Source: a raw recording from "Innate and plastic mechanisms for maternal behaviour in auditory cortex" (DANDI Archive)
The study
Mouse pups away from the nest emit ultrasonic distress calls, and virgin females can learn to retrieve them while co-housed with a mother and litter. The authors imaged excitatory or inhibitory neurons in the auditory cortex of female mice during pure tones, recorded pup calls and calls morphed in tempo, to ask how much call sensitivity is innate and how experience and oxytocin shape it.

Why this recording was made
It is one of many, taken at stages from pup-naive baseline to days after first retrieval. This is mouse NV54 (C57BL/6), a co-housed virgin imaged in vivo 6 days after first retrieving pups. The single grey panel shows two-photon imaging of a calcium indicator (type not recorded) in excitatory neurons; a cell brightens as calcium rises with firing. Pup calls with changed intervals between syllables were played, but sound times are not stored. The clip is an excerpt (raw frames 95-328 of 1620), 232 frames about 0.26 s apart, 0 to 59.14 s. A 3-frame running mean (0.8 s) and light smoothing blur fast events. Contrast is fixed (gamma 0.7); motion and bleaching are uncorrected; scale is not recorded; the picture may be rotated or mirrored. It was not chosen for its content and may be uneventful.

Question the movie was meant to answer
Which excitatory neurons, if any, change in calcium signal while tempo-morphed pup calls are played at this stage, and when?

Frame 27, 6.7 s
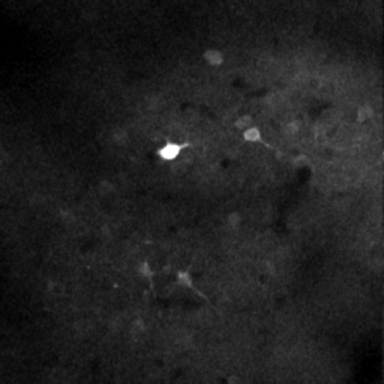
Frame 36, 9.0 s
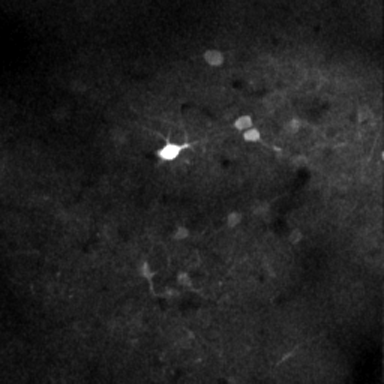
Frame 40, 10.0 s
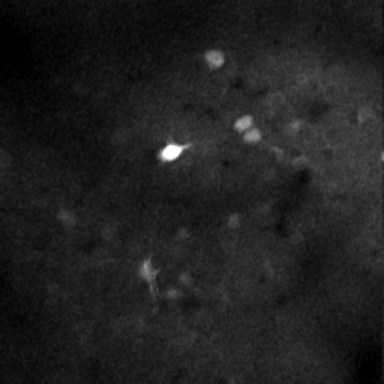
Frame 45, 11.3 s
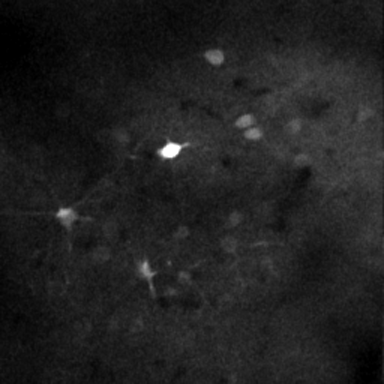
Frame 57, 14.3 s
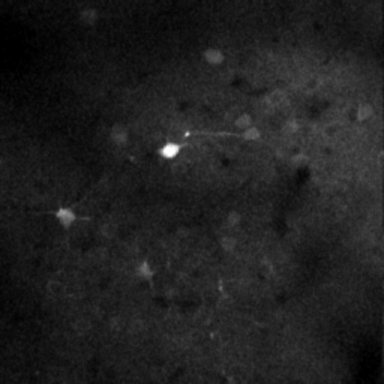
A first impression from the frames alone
Two separated excitatory neurons share a recurring calcium rise about every 10.2 s while other cells follow no common schedule. Seen: the lower paired neuron rises near 6.4, 16.6, 26.6, 37.1, 47.2 and about 57 s. The distant neuron rises alongside it, clearly at 6.7 and 58.6 s, weakly at 17.7 and 27.4 s, and barely in the other two cycles. Both somata already look partly loaded and are dimming at 0 s in the pair, which fits an earlier burst about 4 s before the excerpt. Inference: shared, probably sound-driven input is likelier than chance. A slow internal rhythm is not excluded.

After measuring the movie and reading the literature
Two of 27 neurons keep a ten-second schedule
In one minute of recording from a mouse that had learned to fetch pups, one auditory-cortex neuron brightened in all six 10-second slots, a second brightened with it at varying strength, and the other 25 cell regions measured did not follow the schedule, which is most likely that of the played sounds.

Two limits first. Sound times and tempo order are not stored, so no response could be aligned to a call. The paper could not be opened.

The auditory cortex of this mouse, six days after she began retrieving pups, flares at many places within a minute, mostly without a schedule. Of 27 cell regions measured, two keep one. The lower of two touching somata (L) rises in six of six slots 10.24 s apart (R=0.99); six random onsets match such regularity at any period in 0.02% of draws. A second cell (D), about 157 px away with a long neurite, is positive in six of six and clear in five. D on its own fails correction for 27 regions. It is accepted because it rises with L at zero lag (r=0.73, best of 230 shifts), at a phase that other movies support. Their slot-by-slot strengths look matched only because of the first and last slots (middle four: P=0.48). The soma touching L responds in two of six, and the remaining cells' pooled onsets share no phase (R=0.13). L also rises off schedule near 45 and 56 s.

The first reader left a slow internal rhythm open. Raw-frame numbers argue against it. The phase seen here predicted where locked activity should fall in five other excerpts; it fell within two frames in four (P=0.004 for four of five within three frames). Two of those four are earlier sessions of this same mouse. The fifth, NV37, shows no convincing locked cell, and in the naive session a 41-frame period fits as well as 40. All recordings last 20+40N frames. The rises are therefore timed by the experiment. That they are evoked by calls, not by a click, arousal or movement, is likely but untested; sweeps in a naive mouse drive nearly the whole field on the same clock, so the clock is not specific to pup calls.

The running mean cannot create a ten-second period, and neuropil is a few per cent of L's signal. Tissue moved at two of six onsets.

L and D are recognisable at 24 h by position and neurite. L is locked six of six there, partly clipped; D is variable, near zero in two slots. Whether L's counterpart exists before pup experience is unresolved.

This is what the experiment was designed to evoke. Sparse reliable sound cells are known (PMC7459331, opened), as is their persistence (PMC10703882) and stable complex-sound coding (PMC9347310). What is left is one example in one mouse, plus a recovered trial clock. The full 1620 frames with the morph order would decide whether L ignores tempo and whether D prefers some tempos.

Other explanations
1. Slow internal rhythm (about 1-2%). For: regular spacing within one clip. Against: phase predicted in 4 of 5 other movies, including two other mice.
2. Movement, focus or startle at each slot (about 5% as sole cause). For: displacement at 2 of 6 onsets. Against: 4 of 6 onsets are nearly still, and the soma touching L responds in only 2 of 6. Animal movement itself was not recorded.
3. Light leak or acquisition-block artefact (about 1%). Against: single somata with neurites, different cells in different mice, none in NV37.
4. Chance for L: under 1% (0.02% look-elsewhere). Chance for D: about 5%, since it fails correction alone.
5. Bleed-through or neuropil: about 1%. L's neuropil steps are a few per cent of its signal; D lies about 157 px from L.
6. Non-call cue such as speaker click or arousal (about 10%). Not testable. The sweeps movie shows that the clock is not specific to pup calls.
7. Direct L-D coupling: not testable at 0.26 s with a 0.8 s running mean.

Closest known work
Nearest opened: PMC7459331 (passages read). Same: a sparse set (about 5-7%) of auditory-cortex layer 2/3 cells responds reliably trial after trial. Differs: reward-trained noise or chords, not pup calls.
PMC10703882 (passages read): day-by-day two-photon tracking; reliable bursting cells emerge and some persist. Differs: male mice, chord learning.
PMC9347310 (passages read): identified layer 2/3 cells' complex-sound responses are more stable over 5 days than tone responses. Differs: no pup calls, no maternal learning.
PMC8387235 (passages read): pup-call responses in virgin auditory cortex grow up to retrieval onset (single units, photometry).
PMC13321355 (passages read): c-Fos mapping of pup-call responses; cites the source paper.
PMC7677212 (source): not openable.
Left as new: only the example itself, one pup-call-session cell locked at both 24 h and 6 days in one mouse, and the recovered trial clock. Either may be in the unread source paper.

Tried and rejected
Frame-wide flash or motion as cause. Locking of the upper paired cell: 2 of 6. A clear locked cell in NV37: none; counting pixels with four or more responding trials was diffuse across phases and uninformative. Same-cell match of L in the naive session: not secured. Trial-by-trial amplitude sharing of L and D: dropped, absent as a significant effect in the middle four slots. A five-slot repeat suggested by the five numbers in the session name: one pair of slots only, not pursued.

Averaging and excerpting: the 3-frame running mean spans 0.8 s and cannot make a 10.24 s period; it blurs onsets by about one frame and hides any L-D lag shorter than about 0.5 s. Excerpting limits the test to six slots and could have caught an unusually regular stretch; the four other excerpts at the predicted phase argue against that. Projection: this is a single plane, so out-of-plane light could add to L from the touching cell, but that cell follows a different time course.

